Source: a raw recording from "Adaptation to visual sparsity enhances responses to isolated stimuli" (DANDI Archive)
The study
The authors image genetically targeted neurons of the motion-vision pathways in the optic lobe of living, head-fixed Drosophila viewing light and dark patterns, and ask whether and how these neurons adapt to stimulus sparsity, that is, whether contrast changes are rare and isolated or dense.

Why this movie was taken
It is one of many recordings across cell types, not chosen for what it shows. Mi1 neurons (ON-pathway medulla cells) of a 2-7-day-old female express the voltage sensor ArcLight (listed as +;ArcLD;R19F01), slightly dimmer when depolarised. One optic-lobe plane, 930 nm excitation. Top panel: fluorescence. Bottom panel: difference from each pixel's median in this clip (grey none, white brighter, black dimmer). First minute of 15 min, 0 to 59.62 s, 156 frames; 5 raw frames averaged per frame (about 0.38 s, from the stated 13 frames/s; the file also carries a conflicting rate of 3). Background subtracted and images smoothed, more strongly in the bottom panel, so fast or fine signals may be lost. Bleaching is uncorrected; paired black and white edges may be tissue motion, faint stripes stray stimulus light, speckle photon noise. Stimulus identity and times, scale and orientation are not recorded.

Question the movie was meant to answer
Does Mi1 fluorescence change during visual stimulation, and if so where, when and in which direction?

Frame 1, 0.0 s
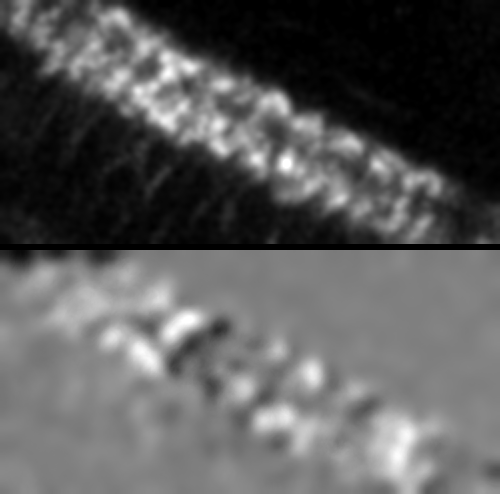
Mi1 neurons carry the ON signal across the fly's medulla: each of the roughly 750 visual columns has one, which takes input mainly from lamina cells such as L1 and depolarises to local brightening through graded voltage rather than sodium spikes. From other work, light hyperpolarises L1 and so cuts its inhibitory glutamate, which helps release Mi1, although GABA receptors shape the ON response too, especially its plateau [PMC6845231]. Mi1 in turn is a major input to the motion-detecting T4 dendrites in the innermost medulla [PMC5435463].

Here Mi1 membranes carrying ArcLight form a dense, lumpy band, a single layer of arbors from many neighbouring columns. Thin, faint neurites leave one side only, roughly parallel, as expected of columnar axons linking this layer to others. The band is probably one of Mi1's end arbors, perhaps the M9-M10 output layer, but the plane does not settle that. Because neighbouring arbors mark neighbouring points in visual space, local dimming would report depolarisation at particular retinal positions, and the study asks whether such responses depend on how sparse the contrast changes are.

At this moment arbors differ patchily from their clip median, with more brighter than dimmer. That could mean relative hyperpolarisation, but less bleaching at the start would also brighten them, and the adjoining bright and dark strips suggest slight tissue displacement. A visual response cannot yet be identified.

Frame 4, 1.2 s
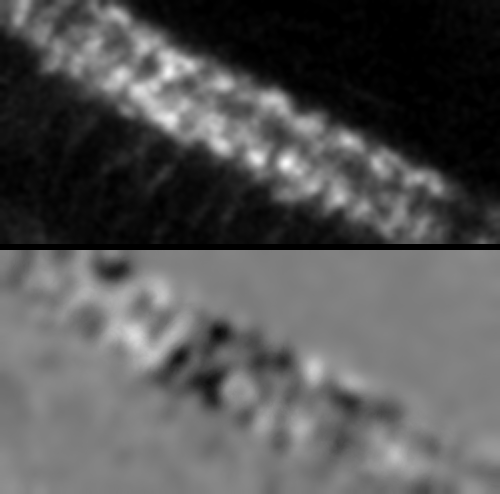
The Mi1 arbors lose much of their early excess brightness by 1.2 s, in several neighbouring columns at once, but this is not yet a clear voltage response. ArcLight dimming of this sign would fit depolarisation as ON input arrives. However, the dark patches in the middle of the layer were already there at the start and do not deepen steadily: they strengthen, partly fade, then strengthen again, next to arbors that stay bright. The unlabelled tissue beside the layer also shows no clear rise in stray stimulus light, so nothing suggests that the screen has just brightened.

From other work, Mi1 calcium peaks at light onset and falls to a lower plateau within about 2 s while a flash stays on [PMC6845231]. Averaging over about 0.38 s would therefore blunt the peak but leave a plateau visible, and a patch lingering for a second would need either sustained light or a non-neural cause.

The layer's texture also softens and the gaps between arbors become less distinct, so brain movement or a small focus change probably contributes, along with early bleaching. The arbors otherwise keep their arrangement, and no column can be singled out as responding.

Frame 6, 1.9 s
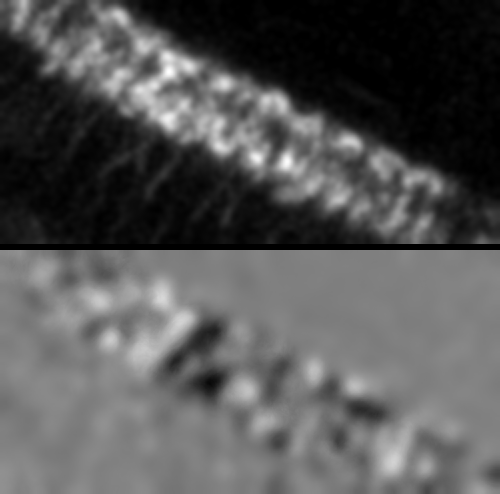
The Mi1 arbors still show no clear voltage response; the brain probably settled back toward its earlier position or focal plane. The arbor texture, softened at 1.2 s, sharpens again through 1.5 and 1.9 s, and the thin neurites leaving the layer become distinct. Voltage would change their brightness, not their sharpness, so this supports the earlier suspicion of brief tissue motion.

The dimmer arbors mid-layer merge into a broader patch at 1.5 s, then partly separate by 1.9 s, beside brighter neighbours. Their straight border crosses the layer roughly parallel to the neurites, along the columnar axis. Depolarisation confined to neighbouring columns could produce such a border, but so could arbors displaced sideways from their median position. Because the border lasts through the whole interval while the dimming around it fluctuates, a standing offset is likelier than repeated ON responses, though sustained local depolarisation is not excluded.

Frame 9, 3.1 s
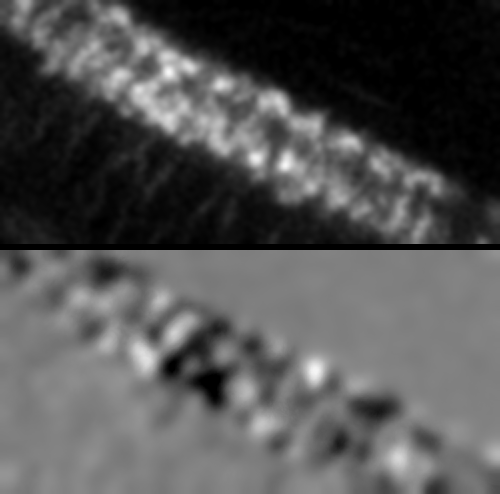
The Mi1 arbors dim further in the middle of the layer, but unevenly, so local depolarisation is possible without being shown. The dark patches deepen from 1.9 to 2.7 s, then ease slightly by 3.1 s while staying below their median. Bleaching cannot explain this, since it should leave arbors brighter than their median this early. Depolarised Mi1 cells would dim in this direction, and a faint dark streak outside the layer, along the neurite side, could be their axons dimming too.

However, the thin neurites fade generally and the arbor texture softens again, as at 1.2 s, so a second small shift or focus change is probably at least part of the cause. Smaller dim patches also strengthen toward both ends of the layer, between arbors that stay bright in the same places. Such a fixed mosaic, lasting over three seconds, fits displaced arbors better than brief ON responses, though sustained local input remains possible.

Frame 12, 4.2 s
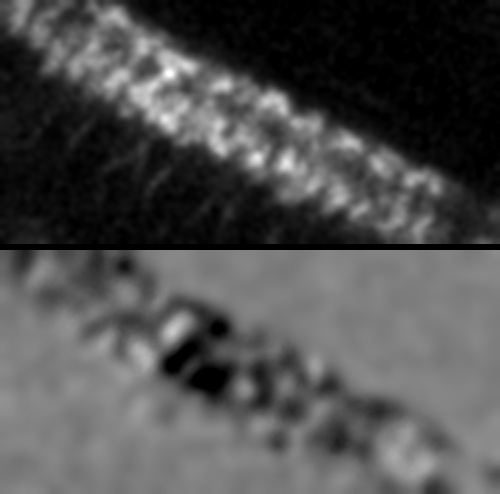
The Mi1 arbors dim together along the layer at 3.8 s, by about 4% more than at 3.5 s, then partly recover by 4.2 s, and this may be a first response to light. Several arbors above their median at 3.5 s fall to or below it, well beyond the persistent mid-layer patches. In the same two frames the grain of the unlabelled tissue begins to rise, as stray light from a brightening screen would make it. Stray light adds signal, so the dimming cannot be the stray light itself; depolarisation across many columns would dim ArcLight in this direction. However, arbor texture and the thin neurites blur at 3.8 s and sharpen again at 4.2 s, so a short focus shift is also likely to contribute.

The mid-layer patches are a separate matter. They were dim for seconds before any sign of light and stay strongly dim after sharpness returns, so neither light onset nor transient blur alone explains them. They lie as strips along the columnar axis beside one arbor that stays bright, which suits a standing sideways offset or a sustained depolarisation of a few columns unrelated to this light. The dark streak among the neurites weakens as they sharpen, which weakens the earlier suggestion that it showed axons depolarising.

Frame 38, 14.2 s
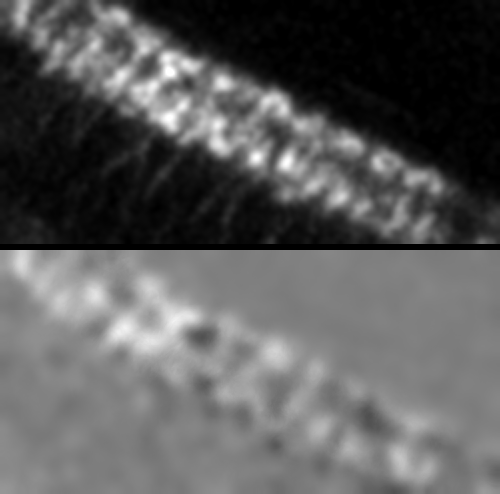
The Mi1 layer now dims sharply and repeatedly, and each dip begins when stray light rises in the unlabelled tissue, so these are probably ON responses. Arbors along most of the layer are near or above their median from 6.5 to 7.7 s, drop by about 8% in one step at 8.1 s, and recover much of the way by 8.8 s. They dip again at 11.9 and 12.3 s and largely recover by 13.1 s. The stray light stays up for nearly 2 s each time, so the layer's deepest dimming marks its onset, as expected of Mi1 cells that depolarise most at light onset and then settle.

At 14.2 s the stray light has just fallen, and most arbors rise above their median, most strongly in columns beside the formerly dim region. Bleaching cannot brighten them. Relative hyperpolarisation fits, because darkening makes L1 release more glutamate onto Mi1. The texture stays crisp at 8.1 and 14.2 s, so focus explains neither well, although it softens at 12.3 and 12.7 s and movement may add to that dip.

The mid-layer columns' longer dimming, present before any stray light, is relieved near 7 s, returns more weakly, and is gone by about 13 s. That slow change does not follow the light and may be tissue drift. The arbors keep their arrangement, showing no lasting structural change.

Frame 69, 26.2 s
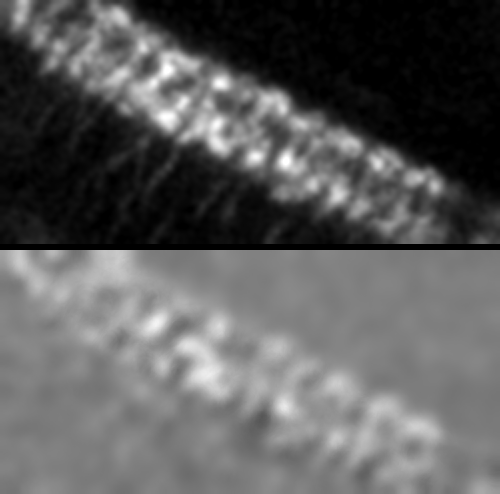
The Mi1 layer as a whole swings between dimmer and brighter states about every 4 s, in step with the stray stimulus light, as many columns depolarising to light and repolarising or hyperpolarising in the dark would do. The brightening under way at 14.2 s peaks at 15.0 s, about 8% above the median, while the unlabelled tissue is dark. Arbors then drop as stray light rises at 16.2, 20.4 and 24.2 s, remain lower through most of each lit period, and brighten again from about 18.1, 22.3 and 26.2 s, as it falls. Bleaching cannot reverse direction like this, and texture and neurites stay crisp through most of the swings.

The response is uneven along the layer. From 25.0 to 25.8 s, with the light still up, the far half has returned to or above its median while columns nearer the opposite end are still dim. Those columns may receive stronger or longer stimulation, or adapt less.

Small movements are superimposed. At 23.5 and 25.8 s, bright and dark strips alternate along the columnar axis, the pattern expected of arbors shifted sideways, and the strongest patches change columns between frames. Single patches are therefore less trustworthy than the shared swing. Arbors and neurites keep their arrangement. The light's pattern on the screen is unknown.

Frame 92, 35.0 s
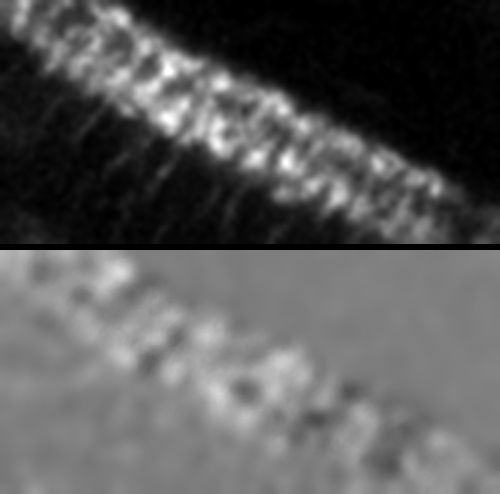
A compact group of neighbouring Mi1 columns probably depolarises whenever the light is up, and now does so twice. From 28.5 to 30.0 s their arbors sit 2-5% below their median while most others are at or above theirs. The whole layer then brightens from 30.4 to 31.9 s, with the stray light down. As the light rises at 32.3 s arbors along most of the layer drop together; most then recover, but the same group stays dim and deepens to about 7% below its median by 33.8 s. It is mostly back by 34.6 s, once the light has fallen.

Movement explains this poorly: the dimming fills the layer's full depth between straight borders along the columnar axis, lacks a matching bright edge, recurs in the same columns, and leaves arbor texture and neurites sharp.

Because columns map visual space, a part of the screen that stays brighter for longer could hold just these cells depolarised, through relief of L1's inhibition and the inputs that sustain the plateau. Alternatively all columns see the same light and this group adapts less. Toward the far end the arbors instead rise above their median later in each lit period, so columns clearly differ.

The straight-edged dimming at the start of the movie lay beyond this group's border and preceded the light, so it is probably something else.

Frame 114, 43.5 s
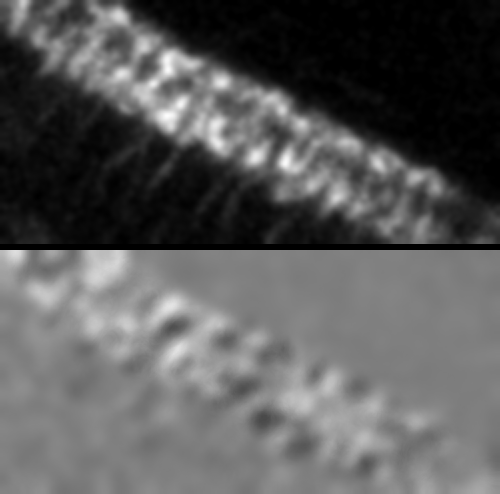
The Mi1 layer dims twice with the light, first cleanly and then mixed with brain movement. From 36.5 to 38.1 s arbors along nearly the whole layer sit about 4-5% below their median, while texture and neurites stay crisp until 37.7 s, and they return to it at 38.5 s as the stray light falls. A step down and up of this length is what depolarisation of many columns during a 2 s light would give. The far half begins to dim one frame before the light is detectable, at 36.2 s, so something else adds there.

The brain then moves. At 39.2 s, in the dark, bright and dark strips alternate along the columnar axis and texture softens, so the arbors have shifted sideways. A signal brightens at the layer's far end at 39.2 and again at 40.0 and 40.4 s, suggesting that different tissue enters the plane, and at 41.5 s the strips run along the layer instead, fitting a shift in depth.

The deep dip at 40.4 s falls on the next rise of the stray light, so an ON response probably contributes to it, but its depth cannot be trusted while focus is poor. Dimming lasts toward the end opposite that signal through 41.2 s and is nearly gone by 42.3 s. In the following dark the layer brightens, by about 4% at 43.1 s. The arrangement of the arbors is unchanged, with no lasting voltage shift apparent.

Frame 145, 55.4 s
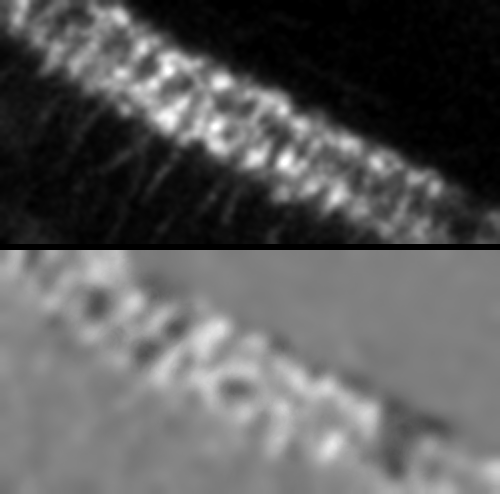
The same group of Mi1 columns that stayed dim at 33 s probably depolarises again between about 52.7 and 54.2 s, while the stray light is up. Earlier lit periods in this interval, from 44.6 and 48.5 s, bring drops of about 3-5% at onset, but bright and dark strips around them show small sideways shifts, so they are less clear. At 52.7 s ArcLight dims along much of the layer in one step, partly recovers at 53.1 s, then dims again in this group and the columns beyond it, away from the layer's middle, through 54.2 s, while mid-layer arbors stay at or above their median. The change fills the layer's depth up to a straight border along the columnar axis, spares a membrane-poor gap between arbors, and leaves texture and neurites crisp. A shared peak at light onset followed by a plateau in some columns only is the best sign yet that light, not movement, drives it.

The stray light falls by 54.6 s, and by 55.0 s those columns are back above their median along with most of the layer, as repolarisation or hyperpolarisation in the dark would give.

At 55.4 s another group toward the layer's far end is dim behind a similar border. No light is up then, a thin dark rim runs along the side away from the neurites, and signal rises just beyond the far end, so slight movement is the likelier cause there.

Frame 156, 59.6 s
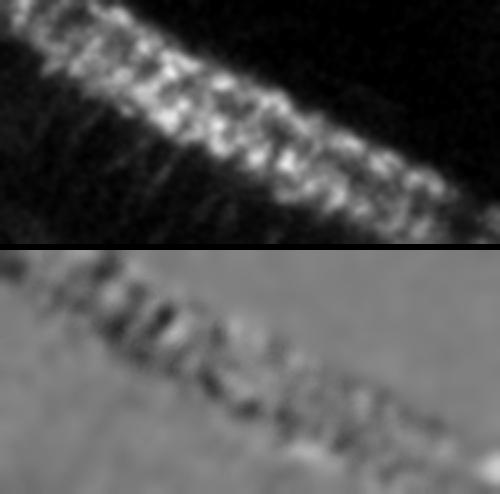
Mi1 arbors dim along most of the layer from 56.5 s, when the stray light rises again, which probably mixes depolarisation with slight movement. The first step reaches nearly all columns in the same frame, so it does not travel from one end. Mid-layer arbors recover by 56.9 s while the columns toward the end opposite the far-end signal stay dim, as in earlier lit periods. Dimming then deepens at 57.7 and 58.1 s, strongest in those columns but now also spreading along most of the layer. In these frames the arbors shift slightly back and forth along the layer, so the later spread is less secure than the first step.

The light is down by 58.8 s, but this time the layer does not brighten. It stays nearly 4% below its median at 59.2 s and still somewhat below at 59.6 s. Movement probably hides or replaces the usual recovery: by 59.6 s texture softens, neurites fade, a bright edge appears outside the neurite side beside dim arbors, and the far-end signal returns, as during the movement around 40 s.

Over this minute Mi1 fluorescence falls when stray stimulus light rises and recovers when it falls, in a cycle of about 4 s. The direction fits ON depolarisation. With the pattern on the screen unknown, adaptation to sparsity cannot be judged.

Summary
Mi1 neurons relay the ON signal across medulla columns. From other work, brightening hyperpolarises L1 and cuts its inhibitory glutamate; this and GABA-dependent inputs let Mi1 depolarise [PMC6845231] and drive T4. Here the ArcLight-labelled arbors of many columns form one layer, probably an Mi1 end arbor, with thin, probably axonal, neurites on one side.

The arbors kept their arrangement while their fluorescence fell and rose about every 4 s. From 3.8 s, stray stimulus light, seen as extra grain in the unlabelled tissue, came on 14 times for about 2 s each. The layer dimmed at every onset, partly recovered, and usually brightened in the dark, most at 15.0 s. One column group stayed dim through several lit periods, clearly at 28.5–30.0, 33 and 52.7–54.2 s. Mid-layer columns were separately dim for most of the first 13 s, beginning before any light. Brain movement contributed at 39–41 s and near 59.6 s.

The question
Yes, most probably. Mi1 fluorescence changes with the stimulus light, and the direction is dimming in the light, meaning depolarisation, and brightening in the dark. The average layer goes from about 1–2% above its median to 3.4% below it in the first 0.4 s of light, eases to about 1% below, and is about 2% above again after 1.5 s of dark. The dimming is about 5–6% toward the end away from the far-end signal, 3–4% in the middle and near zero at the far end. Focus and position do not follow the 4 s cycle. Stray light would add signal evenly, not remove it from some columns. Three other Mi1 recordings show the same cycle and sign. Single events remain uncertain where the brain moved, as at 40.4 and 59.6 s. The screen's pattern is unknown, so adaptation to sparsity cannot be judged.

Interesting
1. After the shared dip at light onset, one column group stays dim and can deepen until the light ends, while the middle recovers and the far end often rises above its median. Columns may see different parts of a pattern, or receive unequal lateral inhibition (moderate confidence in the difference, low in the cause). Uniform flashes and small spots, with each column's receptive field mapped, would separate these.

2. Most of the layer brightens above its median in the dark, and did so most strongly at 15.0 s. This could be hyperpolarisation as L1 resumes glutamate release, or only a return to a resting level higher than the clip median (moderate confidence in the brightening). Longer dark periods, and blocking GluClα and Rdl receptors, would tell.

3. Mid-layer columns were dim before any light and recovered by about 13 s, opposite to bleaching and out of step with the light. Tissue drift is likelier than a change in resting voltage (low confidence). Co-expressing a voltage-insensitive membrane fluorophore would separate them, since movement should change both signals.

